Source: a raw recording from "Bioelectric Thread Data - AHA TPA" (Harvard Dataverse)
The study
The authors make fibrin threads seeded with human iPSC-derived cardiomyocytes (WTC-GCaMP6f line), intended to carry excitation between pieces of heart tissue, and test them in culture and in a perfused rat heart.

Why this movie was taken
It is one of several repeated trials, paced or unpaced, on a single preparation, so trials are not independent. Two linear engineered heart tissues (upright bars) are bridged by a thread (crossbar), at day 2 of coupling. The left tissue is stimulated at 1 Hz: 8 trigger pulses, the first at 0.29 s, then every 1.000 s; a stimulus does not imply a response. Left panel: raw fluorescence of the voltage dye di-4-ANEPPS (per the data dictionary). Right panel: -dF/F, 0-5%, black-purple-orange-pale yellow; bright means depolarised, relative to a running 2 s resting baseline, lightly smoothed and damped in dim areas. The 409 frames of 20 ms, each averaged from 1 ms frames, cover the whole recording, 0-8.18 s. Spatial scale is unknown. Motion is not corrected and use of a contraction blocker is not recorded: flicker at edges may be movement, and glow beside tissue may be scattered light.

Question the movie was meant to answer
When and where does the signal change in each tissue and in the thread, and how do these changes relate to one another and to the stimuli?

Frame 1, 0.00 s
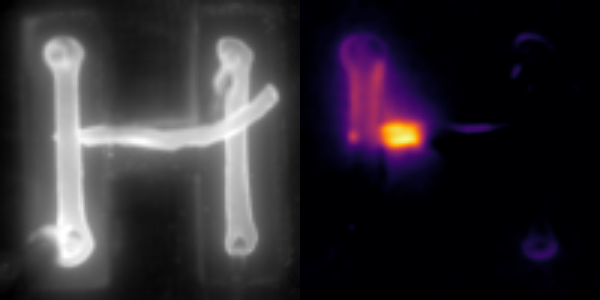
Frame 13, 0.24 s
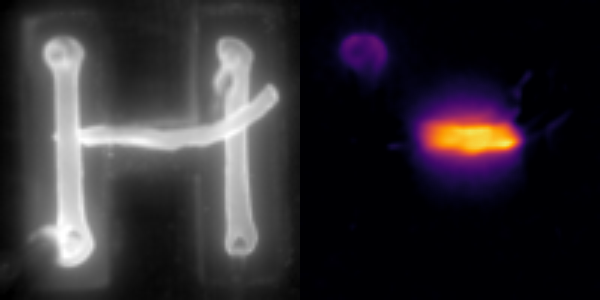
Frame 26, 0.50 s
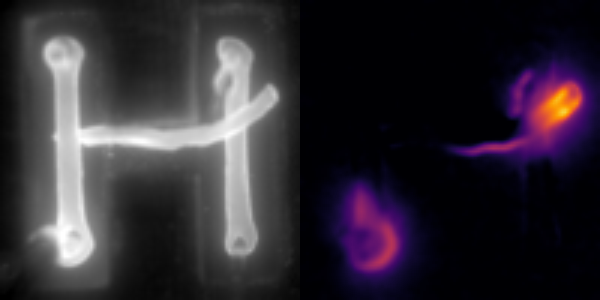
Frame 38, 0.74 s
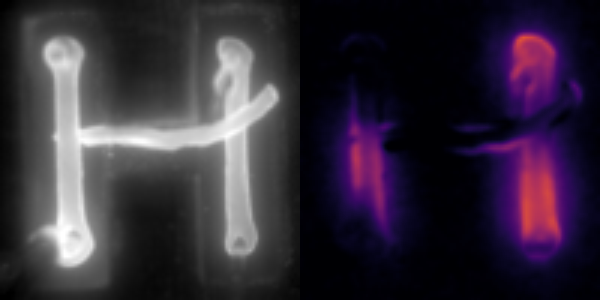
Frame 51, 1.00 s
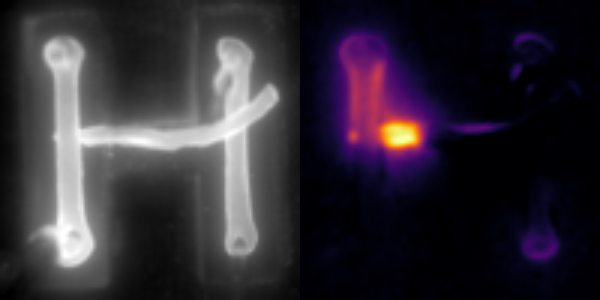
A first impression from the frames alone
The right tissue fires only near the end of the thread's own action potential at the crossing, so transmission works with almost no time to spare. Seen: the thread front passes the crossing at about 0.30 s and the tip lights by about 0.46 s, yet the right shaft first rises at about 0.50 s. By then the thread at the crossing is already fading and only the overhang is strongly depolarised. The sequence recurs (2.57, 3.49, 5.59, 6.54 s). In the kymograph a thread point stays depolarised for only about a quarter of a second, so the roughly 0.2 s exit delay uses most of that time. Known: a source can charge a downstream cell only while it is itself depolarised, so delays near the source's duration lie close to block. Inference: the contact is near its failure limit although no beat is dropped. The overhang, as the last depolarised source nearby, may supply the final current.

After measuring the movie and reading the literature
Bridge hand-off slow, but not shown near failure
A heart-cell thread passed all 40 of 40 recorded beats to a second tissue; about half of the apparent wait is probably travel inside that tissue, so the thread seems to have about half of its electrical pulse left at the hand-off, though the hidden contact itself could not be seen.

The decisive test of a safety margin, pacing this coupled preparation faster or shortening its action potential, cannot be run on these movies. What can be tested is the timing on which the claim rests.

The sequence seen by the first reader is real. In 8 of 8 beats the thread front passes the crossing, the overhang and tip follow, and the right shaft appears 0.26 s after the thread just short of the crossing, with 2-3 ms jitter. On visible onset alone, the exit delay (0.195 s) does about equal the thread's duration (0.191 s).

The description of the source is less accurate. The segment that has faded by then lies before the crossing; the crossing is still at 72-92% of peak. Those pixels may include tissue, so I shifted tissue-free thread waveforms to the crossing. They give 33-60% at its near side and 71-86% at its far side.

Visible onset is also probably not capture. Right-tissue activation forms a V around a point under the thread, in raw signal as well as display and at three thresholds. The inferred hand-off is 0.08-0.10 s after the front passes mid-crossing, when the thread there is at 84-99% of peak. Fits near to and far from the crossing agree, and the same kind of extrapolation in the left bar missed by only 2-4 ms at 1 Hz. The two limbs nevertheless disagree by 43 ms at y=122, and conduction in the hidden tissue is assumed, not seen.

So "almost no time to spare" is not supported. All 40 of 40 thread beats in six recordings captured the right tissue, and alternation at 1 Hz was about 1 ms. This shows reliability up to the rates recorded, not a measured margin. The overhang need not be the final source, since the tip is at 22% of peak at the inferred hand-off; a contribution is untested.

A smaller finding remains. Exit delay is about 0.1 s in 3 of 3 movies at 1 Hz and about 0.05 s in 2 of 2 at 0.5 Hz, a larger change than in thread or tissue conduction. Against it, the 0.5 Hz control error was 12-15 ms, and in unpaced beats only one of the two limbs followed cycle length. All recordings are one preparation. Source-load delay is established, with the Purkinje-ventricle model the nearest opened; this is a new instance only. The dataset record reports only that propagation succeeds.

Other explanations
1. Near-failure exit (the reader's). For: visible delay/D50 is about 1.0 at 1 Hz; near-side template 33-60%; exit delay is more rate-sensitive than conduction. Against: inferred delay/D50 0.4-0.6 at 1 Hz; 40/40 capture; no alternation; jitter 2-3 ms. Regular 1:1 capture does not by itself prove a wide margin. About 15%.
2. Overhang supplies the final current. For: overhang is at 97-99% at visible onset. Against: V origin at the crossing, tip at 22% at +0.17 s; right edge leads by 2-8 ms below the crossing and 8-17 ms at y=82, where overhang glow confounds it. About 7% as a needed source; a contribution is untested.
3. Display or optical artefact. Smoothing, 20 ms averaging and scatter can blur crossing pixels and create the pre-onset humps beside the thread; they do not create the V, which is present in linearised raw signal with the same origin. About 3%.
4. Right tissue fires by itself. Against: fixed order on 8/8 irregular unpaced beats. Under 2%.

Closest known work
Nearest opened: PMC9081695 (passages), simulated Purkinje-ventricle junction, where source-sink mismatch gives sudden slowing and delay. Same principle; left as new is only a measured exit delay for this thread-to-tissue contact and its change with cycle length.
PMC12477673 (passages): hiPSC tissue in rabbit heart, delay 89±50 ms, 2:1 to 4:1, attributed to field effect; ours is 1:1 with 2-3 ms jitter.
PMC6004416 (passages): cardiomyocyte-seeded fibrin microthreads, conduction 3.7 to 24 cm/s; no tissue bridge in passages read.
PMC9583221 (passages): two-part engineered tissue, sinoatrial end drives atrial end; no exit delay in passages read.
PMC6864514 (passages): pacemaker spheroids and monolayers as a source-sink model.
PMC7031392 (passages): conduction-velocity restitution in hiPSC rings.
PMC13710728 (abstract opening only): rate-dependent conduction slowing in engineered heart tissue.

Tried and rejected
First visible shaft onset as hand-off: rejected, as it includes tissue travel. Thread state from crossing pixels alone: rejected, because D80 there (0.40-0.45 s) exceeds tissue-free thread (0.25-0.33 s). Left-right edge lead as evidence of overhang drive: small, confounded by glow. The 30% level in the unpaced movie gave an unstable origin (y=83, negative time). The upper-limb fit in the unpaced movie gives an implausibly short 0-0.018 s; reported as a conflict, not used. Unpaced relation is not strictly monotonic: the 3.22 s interval has a longer delay than two of the shorter ones or equal within error. First T80 average mixed in a partial beat, redone. A check stopped before the last two movies; a check finished them.

